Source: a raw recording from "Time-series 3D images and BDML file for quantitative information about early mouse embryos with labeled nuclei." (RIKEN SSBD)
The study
Fifteen living ICR mouse embryos with fluorescent histone H2B were imaged in 3D every 10 min for about 3.5 days from the pronuclear stage, to develop a method for segmenting nuclei. Eleven carry H2B-mRFP1; four, imaged under different conditions, carry H2B-mCherry.

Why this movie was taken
It is one of the eleven H2B-mRFP1 recordings, not chosen for any event. It shows one preimplantation embryo (strain Jcl:MCH(ICR)) in culture, with no treatment recorded. Grey is H2B-mRFP1, marking chromatin (nuclei, mitotic chromosomes, polar-body chromatin); cell outlines are not labelled. Confocal, 20x oil lens. Only every 50th time point is in the files: 11 frames, 8 h 20 min apart, 0 to 83 h 20 min after imaging began (times inferred from file numbers; time since fertilisation unknown). Whole divisions can fall between frames, and single nuclei cannot be reliably followed. Each frame is a maximum projection of 51 planes 1.75 µm apart, so nuclei at different depths can overlap. Lightly smoothed; enlarged to 0.2 µm per pixel; field 106 x 100 µm. Fixed contrast (gamma 0.55, brightest spots clipped), no bleaching or drift correction.

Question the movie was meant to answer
What can be seen of the number, size, shape, brightness and arrangement of the labelled chromatin at each sampled time, and does any of it change?

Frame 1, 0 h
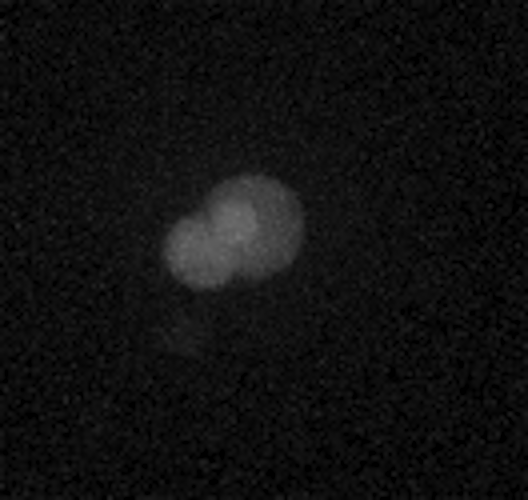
The system is a mouse embryo at the one-cell stage, when egg and sperm genomes still sit in separate pronuclei. In mouse zygotes generally, the pronuclei swell, replicate their DNA and move together at the cell centre. Their envelopes then break down, and the parental chromosomes come together on the first mitotic spindle. Cleavage divisions follow without overall growth, partitioning the egg into smaller cells that later form a blastocyst. H2B-mRFP1 enters nucleosomes, so it reports where chromatin lies and how it is packed; the recording asks how its number, size and arrangement change over 3.5 days.

The zygote is now in interphase, with two rounded pronuclei close together or overlapping in depth, one about 20 µm across and the other about 15 µm. Their smooth outlines and diffuse signal argue against condensed chromosomes, so mitosis has not visibly begun. The larger is probably paternal, as is usual in mouse, but nothing here marks parental origin. The smaller is brighter, perhaps because its chromatin is more concentrated. A disc about 9 µm wide within the larger pronucleus's outline is about twice as bright as the rest of it. The larger pronucleus carries such a disc in three other embryos of this dataset too, so it is probably a nucleolus precursor body rather than a polar body that happens to overlap. Mouse pronuclei typically gather this material into one large body (PMC6101414), and overexpressed H2B can collect in nucleoli of cultured cells (PMC6165600). A very faint patch nearby could be a polar body.

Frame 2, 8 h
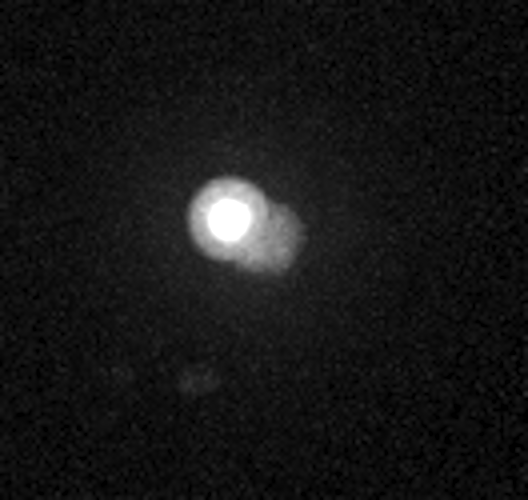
The embryo's chromatin has taken up much more H2B-mRFP1 over these hours, and both nuclei are far brighter than at the start. Probably newly made and maturing fusion protein is entering nucleosomes, although the source of the reporter is not recorded.

The two nuclei are now similar in size, each about 15–16 µm, where one was about 20 µm before. Both remain rounded and interphase-like, without resolvable chromosomes or reporter spilled through the cytoplasm, as happens in mitotic zygotes of this dataset. One reading is that the zygote divided between samples and the sister nuclei lie at different depths, which could also explain why one looks dimmer. A new two-cell embryo in the same dataset has a matching pair of 16 µm nuclei, so the lost size difference favours this. But cell boundaries are unlabelled, so two pronuclei still close together cannot be excluded.

The clipped core, 8–9 µm wide, over the brighter nucleus is probably H2B concentrated inside it, in or around nucleolus precursor material. The nuclei of that other two-cell embryo hold similarly clipped clumps, whereas separate polar-body-like patches in these recordings stay dim, making an overlapping polar body less likely. The separate faint patch persists and has gained little signal, consistent with a degenerating polar body.

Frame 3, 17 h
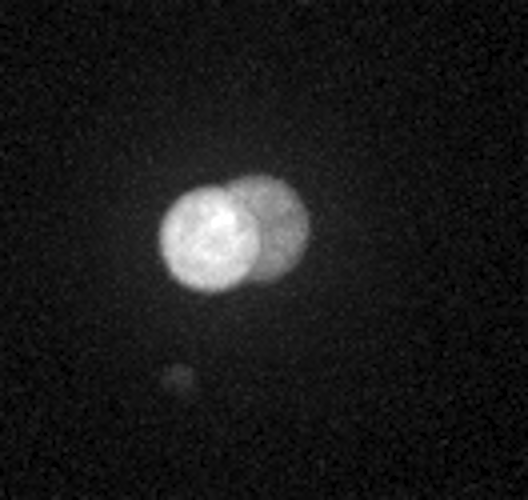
The embryo's two nuclei have grown in interphase, from about 15–16 µm to roughly 20–22 µm each, or about twice the volume or more. Neither has dimmed despite this swelling, so each probably holds more H2B-mRFP1, as expected if nucleosomes are still being loaded during and after DNA replication.

The near-equal sizes and the elapsed time favour two sister nuclei of a two-cell embryo over lingering pronuclei, though the cleavage itself was not sampled. In mouse, the two-cell stage has an unusually long G2, when the embryonic genome becomes strongly active. Mottled, smooth-edged chromatin fits such an interphase.

The intense core has dispersed, leaving only a bright patch about 5 µm across. Probably H2B concentrated inside the nucleus has spread into the surrounding chromatin as the nucleus enlarged; two-cell nuclei of another embryo in this dataset lose their own intense clumps over the same hours. A polar body that lost signal or moved away is a weaker alternative, since a maximum projection could not hide a brighter body behind the nucleus. The separate faint patch, about 6 µm wide, persists with little signal, still consistent with a degenerating polar body.

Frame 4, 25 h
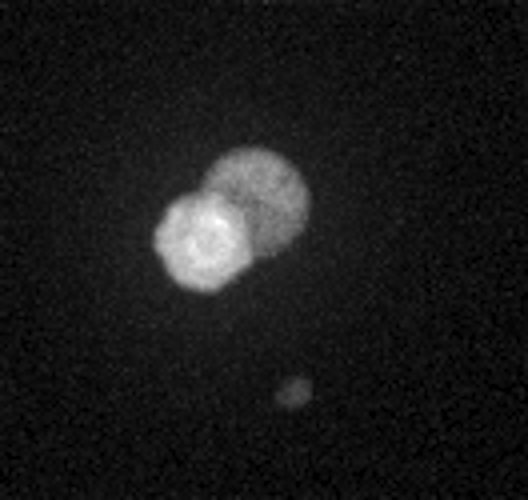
The embryo still has two interphase-like nuclei, so no net cleavage is visible over these 8 h. If the first division came before 8 h, this pause fits the mouse two-cell cycle, which usually lasts close to a day, much of it in G2. Growth has levelled off, with the nuclei still about 20 and 22 µm across, as expected if DNA replication and most nuclear swelling are over.

The brighter nucleus has changed shape, from a smooth disc to an angular outline with several blunt corners. Its envelope is probably folding or being pulled by the cytoskeleton, perhaps as it approaches prophase ahead of its rounder sister, but no separate chromosomes confirm condensation. A ring of brighter chromatin about 8–10 µm wide encloses a dimmer centre, possibly a nucleolus precursor body, and the former bright patch has shrunk.

The faint body, if it is the same one, now lies about 23 µm away and is slightly brighter. Because the nuclei moved much less, a polar body probably drifted beneath the zona.

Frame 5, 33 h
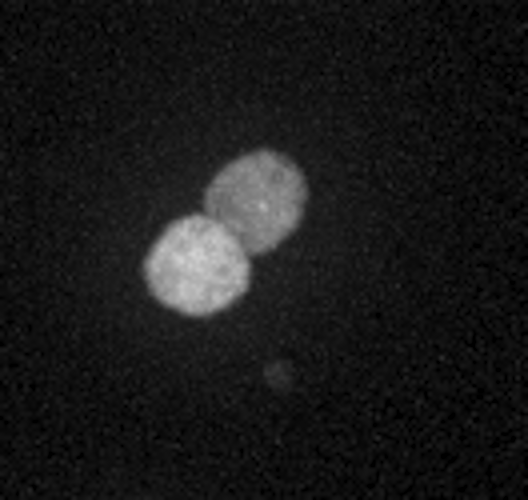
The embryo's two nuclei remain in interphase, so no net cleavage is visible. The prophase I suggested at 25 h now looks unlikely, because mitosis would have followed within an hour or so; instead, the angular nucleus has rounded up, stayed about 20 µm across and lost its bright ring. Chromatin clustered around a nucleolus precursor body probably dispersed. Its signal is also about a fifth weaker without measurable swelling, so bleaching, loss of reporter or a depth shift is likelier than dilution by growth.

The dimmer sister is now more oval and has a compact focus about 2 µm wide, perhaps clustered pericentromeric heterochromatin, which forms chromocentres in mouse two-cell nuclei. The brighter nucleus has shifted about 5 µm, ending most of the overlap; embryo rotation or nuclear movement could do this.

If cleavage came near 8 h, this two-cell stage has lasted about a day. That is no sign of stalling: another embryo in this dataset, in its first mitosis at 8 h, is only now in its second. Two others have already reached four nuclei, so this embryo is at the slower end. Arrested pronuclei remain possible but unlikely. The putative polar body has faded, consistent with degeneration or changed depth.

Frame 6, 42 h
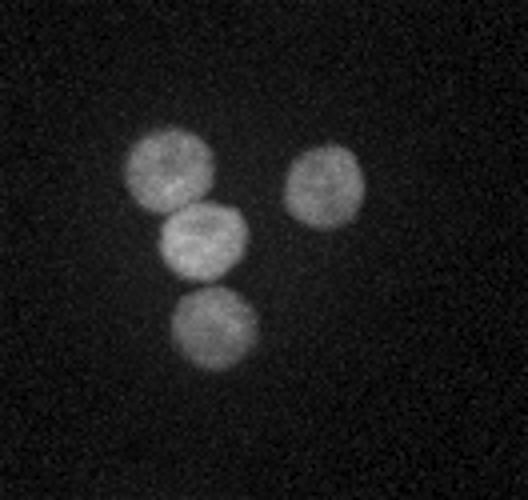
The embryo has completed its second cleavage: four rounded interphase nuclei replace two, so both blastomeres divided within these 8 h, mitosis itself going unsampled. This rules out the arrested pronuclei I left open at 33 h; two such divisions could hardly fit in one interval, so the earlier pair were two-cell nuclei.

The new nuclei are about 16–18 µm across, against roughly 20 µm before, so each has a little over half the volume. That fits halving of the DNA and partitioning of a fixed cytoplasm without growth. Their near-full, smooth outlines suggest they left mitosis some time ago. H2B-mRFP1 signal per unit of nucleus is about 40% lower on average, more than expected if DNA and nuclear volume simply halve together. Dilution by unlabelled histone, bleaching or greater depth could each contribute, and depth probably explains part of the spread among the four. Dim patches beside brighter chromatin in two nuclei are probably nucleolar regions.

Three nuclei lie in a row, the fourth about 27 µm from its nearest neighbour, but depth hides the true arrangement. The putative polar body is no longer visible, having degenerated, moved away or been masked by a nucleus.

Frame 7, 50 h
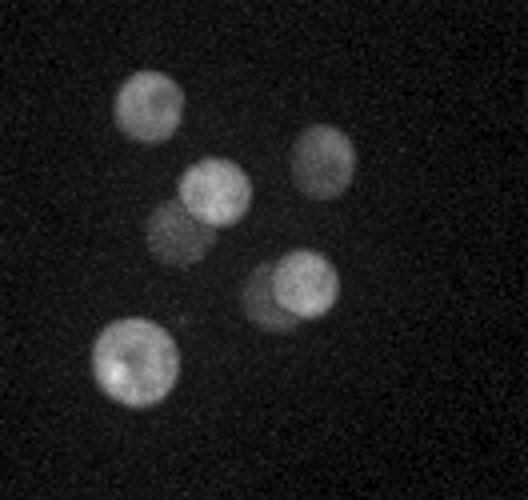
The embryo is partway through its third cleavage: three of the four blastomeres appear to have divided, giving six small nuclei, while one lags with a large nucleus. The small nuclei are about 13–15 µm across and the large one about 18 µm, roughly twice the volume, matching an undivided four-cell nucleus late in interphase. Such asynchrony is common in mouse, where blastomeres cycle independently. An eighth nucleus hidden in depth is possible, but the large nucleus makes seven cells the simpler reading.

All seven are rounded interphase nuclei, so mitosis again went unsampled. Their wider, overlapping spread suggests daughters have packed into several layers. Three are dimmer at similar size, more likely from depth than from less chromatin.

In the lagging nucleus, a dim centre is probably a nucleolar region, and an intense focus about 4 µm wide beside it may be clustered heterochromatin. Polar-body chromatin overlapping in depth is an alternative, but there is no sign of condensed mitotic chromosomes.

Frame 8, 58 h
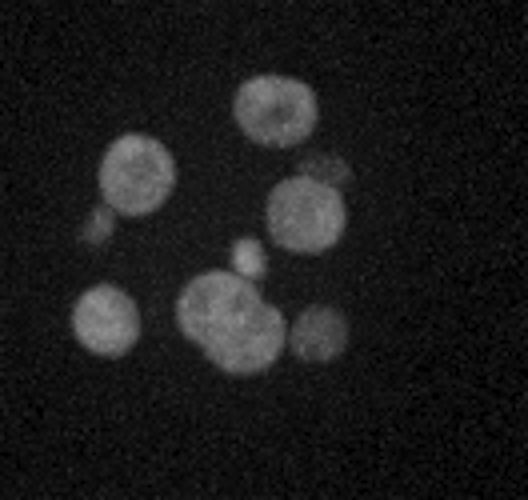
The embryo has probably finished its third cleavage and has at least eight cells, most in interphase. Eight rounded nuclei are present, two partly overlapping, where there were seven at 50 h. The lagging blastomere's large nucleus with its intense focus is gone, so that cell most likely divided, supporting the earlier seven-cell count.

Most of the nuclei have grown, from 13–15 µm to about 14–17 µm. This fits DNA replication and chromatin decondensation without net division. Their slightly weaker signal may reflect H2B-mRFP1 diluted by swelling, bleaching or depth. Two dim nuclei are only about 11–12 µm across and could be the laggard's younger daughters, though depth could make them look smaller.

Two smaller bodies have appeared: a bright one about 7 × 9 µm and a faint one about 6 × 8 µm, some 30 µm apart. The small bright body is as bright as the brightest full-sized nuclei, so its chromatin is compact. Newly separated or reforming nuclei look like this in another embryo of the dataset, where a pair of bright 8–9 µm bodies lies among larger nuclei. A fourth cleavage may therefore have begun, making nine or ten cells. Polar-body chromatin is less likely for the bright one, as the separate polar-body-like patches in these recordings stay dim; it remains possible for the faint one, and micronuclei from missegregated chromosomes are an alternative for either.

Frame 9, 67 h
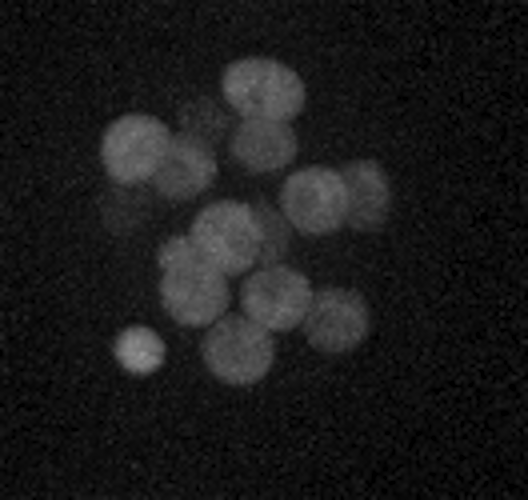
The embryo has gone through most or all of its fourth cleavage: about 15–16 nuclei are now present, up from eight plus two small bodies, so nearly every blastomere divided within these 8 h. Overlap and three very faint nuclei, probably deep, make the count approximate. No condensed chromosome plates are visible, so mitosis again went unsampled.

Most nuclei are now about 13–14 µm across, down from 14–17 µm, while their overall spread has barely widened, as expected when cleavage partitions a fixed volume. In mouse, this round generates the first inner cells, but these nuclei cannot be assigned inside or outside positions.

H2B-mRFP1 has weakened to roughly half its previous nuclear signal. The nuclei lost only about a third of their volume while their DNA halved, so looser packing could explain part of this. Dilution by unlabelled histone, bleaching or greater depth must explain the rest. One nucleus stays brighter and only about 10 µm across, probably a recently divided cell whose chromatin is still compact; polar-body chromatin is less likely at this brightness. The small bodies from 58 h cannot be traced.

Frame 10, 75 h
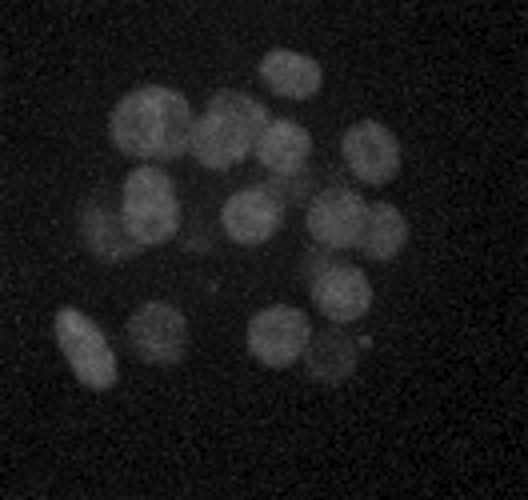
The embryo is in a fifth round of cleavage under way in only some cells, and may be starting to turn from a compact ball into a blastocyst. About 17–20 nuclei are now present, up from 15–16. Many are 11–13 µm across, down from 13–14 µm, while one near 16 µm may be an undivided cell late in interphase. Overlap and faint, deep nuclei make this a minimum.

The nuclei have spread from about 58 to 70 µm in one direction, and a gap among them is about 16 µm across at its roundest part and up to 24 µm at its longest, against about 11 µm for the widest gap at 67 h. This would fit fluid beginning to enter a blastocoel, which in mouse follows ion and water transport by the outer trophectoderm. But the cavity itself is unlabelled, and gaps this wide also lay between the nuclei of the eight-cell embryo, so spacing alone cannot establish it. An outer nucleus about 17 × 8 µm, smooth and too broad for a metaphase plate, is better evidence: it is probably a flattening trophectoderm nucleus seen edge-on. If it was the compact bright nucleus nearby at 67 h, the polar-body option weakens.

Two specks about 2 µm wide may be micronuclei or apoptotic fragments.

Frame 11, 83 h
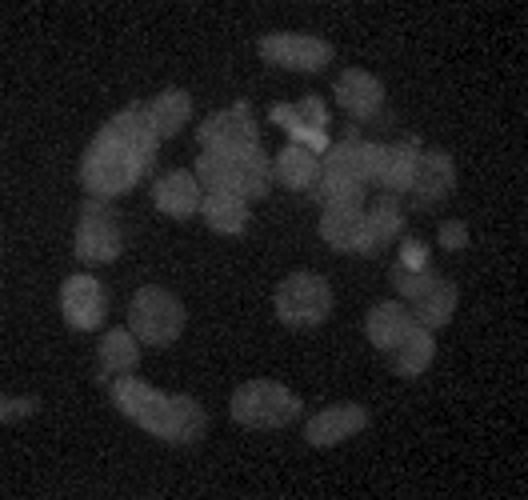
The embryo is now very probably an expanding blastocyst near the end of its fifth cleavage: about 28–32 nuclei are present, up from 17–20, and many are only 9–11 µm across. Crowding makes the count approximate. Their spread has grown from about 70 to 80 µm, around a larger nucleus-poor region some 30–37 µm wide, supporting continued fluid entry into a blastocoel.

Several outer nuclei are elongated along the rim, one about 15 × 7 µm, as expected for trophectoderm stretched around the cavity. Two rounder nuclei projected inside the ring may be similar cells seen face-on. The crowded nuclei on one side could include the inner cell mass, but no lineage marker confirms this.

A bright, irregular mass about 12 µm across is probably condensed mitotic chromosomes, the first likely mitosis sampled. Apoptotic fragmentation is an alternative, and also possible for the compact 5–6 µm body elsewhere. A body well outside the ring, cut off by the field edge, may belong to a neighbouring embryo or be polar-body chromatin.

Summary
A mouse zygote cleaves without overall growth, then pumps fluid inward to form a blastocyst; H2B-mRFP1 shows this through its chromatin. At 0 h two unequal pronuclei lay close together, the larger with a bright inner disc that is probably a nucleolus precursor body. The first cleavage went unsampled, probably before 17 h: the two nuclei at 17–33 h, about 20–22 µm across, are best read as two-cell sisters because four followed at 42 h. Blastomeres then cycled out of step, giving about seven nuclei at 50 h and eight to ten at 58 h. About 15–16 were present at 67 h, 17–20 at 75 h and 28–32 at 83 h, while typical diameters fell to 9–11 µm. A gap among the nuclei at 75 h was equivocal, but by 83 h they ringed a much larger nucleus-poor region. With elongated nuclei along the rim, this very probably marks a blastocoel lined by trophectoderm. Inner cell mass could not be identified. Only one likely mitosis was sampled, at 83 h, so the divisions are inferred from counts.

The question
Partly answered. Number clearly rises from two to about 30 (0, 42, 50, 58, 67, 83 h), exactly at 42 h but approximately once nuclei overlap. Size falls overall (25, 42, 67, 83 h), with growth within interphase at 8–17 h. Shape stays mostly round until elongated rim nuclei appear at 75–83 h. Arrangement changes from a close pair to a cluster, then a ring. Brightness rises strongly by 8 h, peaks at about 17 h and then falls to roughly a seventh of that by 83 h, but depth, bleaching and clipping prevent reading it as histone amount. Division timing, lineage, true 3D positions and polar-body fate remain unresolved, because samples are 8 h 20 min apart and projected.

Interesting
1. Nuclei shrink less than halving of volume at each later cleavage would predict. Taking them as spheres, their summed volume roughly doubles between the two-cell stage and 67 h. If cytoplasmic volume stays fixed, the nuclear share of the cell rises, as 3D measurements of mouse embryos have already shown (PMC4913252). Whether this influences transcription or cell cycle length is open; test by 3D segmentation with a membrane marker, at matched cell cycle stages, then by altering cell volume.

2. H2B-mRFP1 rises early, then fades. A limited supply, such as injected mRNA, may be diluted by unlabelled histone as DNA replicates. But the brighter two-cell nucleus already weakens between 17 and 33 h, with no division, so bleaching or loss of reporter probably contributes. The fading is clear and recurs in three other embryos of the dataset, its cause uncertain; test with depth-corrected totals per embryo, altered laser exposure and a continuously expressed H2B reporter.

3. The bright irregular mass and compact body at 83 h could be mitotic or dying cells, the latter perhaps part of blastocyst quality control. I favour mitosis for the mass, with low-to-moderate confidence, and am undecided about the body. Test with the preceding 10-min stacks, phospho-histone H3 and cleaved caspase-3.

